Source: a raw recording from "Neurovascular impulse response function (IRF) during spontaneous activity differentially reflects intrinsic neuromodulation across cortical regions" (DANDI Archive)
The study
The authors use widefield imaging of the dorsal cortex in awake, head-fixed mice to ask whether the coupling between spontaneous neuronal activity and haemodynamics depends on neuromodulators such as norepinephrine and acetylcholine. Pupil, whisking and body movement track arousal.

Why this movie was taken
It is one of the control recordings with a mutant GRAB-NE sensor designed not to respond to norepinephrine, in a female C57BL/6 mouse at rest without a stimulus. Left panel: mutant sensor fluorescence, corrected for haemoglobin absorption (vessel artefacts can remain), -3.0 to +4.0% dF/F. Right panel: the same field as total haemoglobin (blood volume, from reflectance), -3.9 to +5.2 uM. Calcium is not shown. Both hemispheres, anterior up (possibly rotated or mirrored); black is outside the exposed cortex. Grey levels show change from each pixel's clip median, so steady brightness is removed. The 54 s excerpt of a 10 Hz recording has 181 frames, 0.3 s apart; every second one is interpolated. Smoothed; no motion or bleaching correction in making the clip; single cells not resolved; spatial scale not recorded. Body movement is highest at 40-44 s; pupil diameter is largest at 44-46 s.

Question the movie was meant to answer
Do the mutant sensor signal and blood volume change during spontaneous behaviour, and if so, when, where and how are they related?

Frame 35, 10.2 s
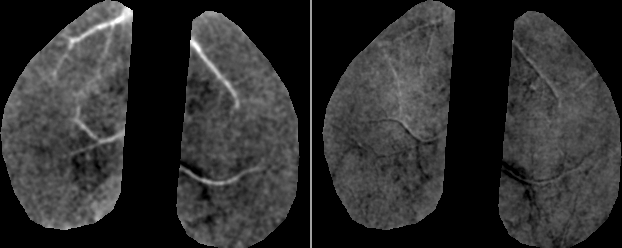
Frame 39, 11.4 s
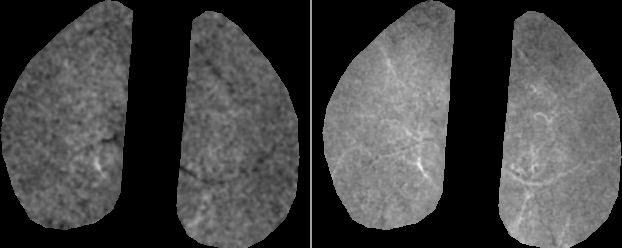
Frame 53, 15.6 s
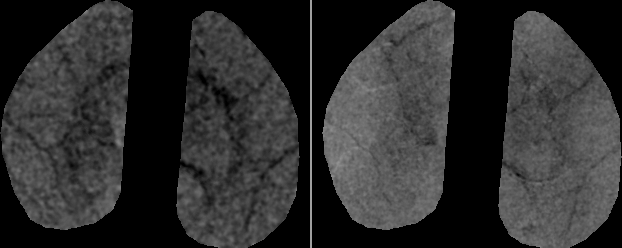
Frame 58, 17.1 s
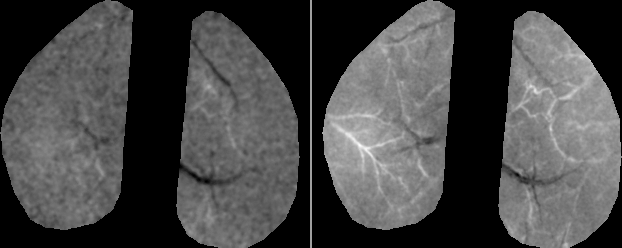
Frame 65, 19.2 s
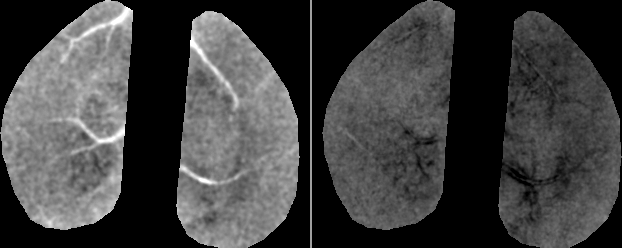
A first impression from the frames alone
A mirrored arc of ligand-insensitive sensor signal recurs with blood peaks and inverts at troughs. Frames: bright arcs appear at 9.0, 18.3, 29.1, 35.4 and 39.9 s near blood peaks. The same bands turn dark at 15.6, 27.6, 33.9 and 46.2-47.7 s, when blood is low. The band partly follows the looping medial artery but is wider, appears in both hemispheres, and equally full lateral arteries have no counterpart. Inference: the band may mark a cortical area border, the watershed between anterior and middle cerebral artery territories (where pial anastomoses lie), a band of high sensor expression, or a zone of activity-linked flavin or pH signal. Uniform correction error does not explain its shape. If functional GRAB-NE shows the same arc, part of its apparent norepinephrine map would be ligand-independent.

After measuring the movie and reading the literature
Sensor arc is probably mis-scaled blood correction
A paired arc in recordings of a norepinephrine-blind sensor is real and copies local blood volume almost instantly in 4 of 4 control clips (3 mice), so it is most likely a leftover of the blood correction, although the uncorrected data needed to prove this were not available.

The test that would settle this, refitting uncorrected fluorescence pixel by pixel, could not be run: the clips hold only corrected maps, without baseline images or sensor-free mice. What follows is strong indirect evidence.

The first reader's observation is right. The mutant sensor, which should not sense norepinephrine, shows paired medial arcs that brighten and darken with blood volume: 10 of 10 cited frames have the stated sign. Over the clip the contrast is positive at 13 of 13 blood peaks and negative at 13 of 13 troughs; across all four mutant clips, 52 of 56 and 55 of 55. The map repeats in the same mouse's second run (r 0.97), and blood-locked medial arcs or rims of other outlines appear in the other two mice.

Biology should usually precede blood. Here the contrast follows local haemoglobin at zero lag, r 0.97-0.98, with almost constant gain through rest and movement. With region and coefficients both held out, one haemoglobin coefficient per pixel removes 91-97% of arc variance in 8 of 8 half-clips, close to the reader's own refuting result. Random tissue gives at most 0.27 %/uM against 0.39-0.49, and the gain is below the rough size of a full optical correction. I infer uneven, mostly excessive haemoglobin correction in the arc, about 85%. A uniform coefficient on non-uniform tissue can draw a shape.

Several results weaken this. Calcium led blood in only one of two control clips, so the timing method is only partly validated. In B6_248 the contrast slightly trails blood. The few per cent left after correction is structured. Blood amplitude also contributes to the arc-disc difference, and lateral under-correction is weak. The same reflectance feeds both the correction and my blood trace.

The clip-making cannot have produced it: a constant median was subtracted, interpolated frames were dropped, and smoothing is local. Each clip is 54 s of 600 s, so whole-recording constancy is untested. The authors' upstream correction could have produced it, and that is the proposed cause.

What draws the ring is untested: expression depth, focus on curved glass (a caution in the related instrument paper), scattering or vascular territory. The two functional clips, one mouse, lack this arc; a different blood-locked region there makes a wider warning possible, not shown.

The source paper was not found. The nearest opened work reports uneven blood contamination of GFP and GRAB signals, and theory explains it by photon pathlength and fluorophore depth. Only this particular shape, in three mice, is left as new.

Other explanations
Flavin, pH or neural signal (about 7%): should normally lead blood volume (established knowledge). No lead was seen in 4 of 4 clips; B6_248 slightly trails. Calcium is absent from the mutant clips, so not excluded.
Larger blood swings or vascular territory: partial contributor. Arc HbT sd 0.93-1.33 vs lateral 0.80-1.13 uM; slope map vs HbT-gain map r 0.18-0.53; arc-disc contrast vs HbT difference r 0.65-0.74. It cannot by itself give different slopes per uM of local HbT.
High expression or baseline brightness: an indirect noise proxy is lower, not higher, in the arc (0.79-0.89 of median vs 1.03-1.10 laterally; map r -0.30 to -0.07). The proxy is contaminated (HbT noise looks similar). Expression depth untested.
Cortical area border: not tested (no landmarks); different outlines in 3 mice argue against one shared border.
Motion, bleaching, flicker, display: large vessels masked, common drift subtracted, slope unchanged in moving blocks, saturation <0.2%.

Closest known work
Nearest: PMC12119086 (opened). GFP and GRAB signals in mouse cortex carry large blood contamination that varies over regions and depth; widefield GRAB-NE1m resembles GFP. Same: ligand-independent, spatially uneven sensor signal. Different: no mutant GRAB-NE, no residual after two-wavelength correction, no paired arc in the passages read.
PMC5003860 (opened): theory that cross-talk depends on pathlength and fluorophore depth, and that correction pathlengths are estimates. No arc in the passages read.
PMC11177117 (opened): similar microscope, fixed Monte-Carlo pathlengths, warning that curved glass samples depth unevenly. No residual map in the passages read.
PMC7647397: title and abstract only. Valley 2020 and Lohani 2022: cited only, not opened.
Left as new: only the repeatable medial shape and its gain in 3 mice.

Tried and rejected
Global sensor vs HbT correlation: weak, mixed with slow arousal signal. HbT gain as sole cause: partial correlation only. Noise proxy for brightness: contaminated, does not copy the arc. Calcium as driver in functional clips: |r| up to 0.35, inconsistent. Calcium-HbT lag as positive control: worked in 1 of 2. Not run: atlas registration, focus contour, raw-fluorescence refit.

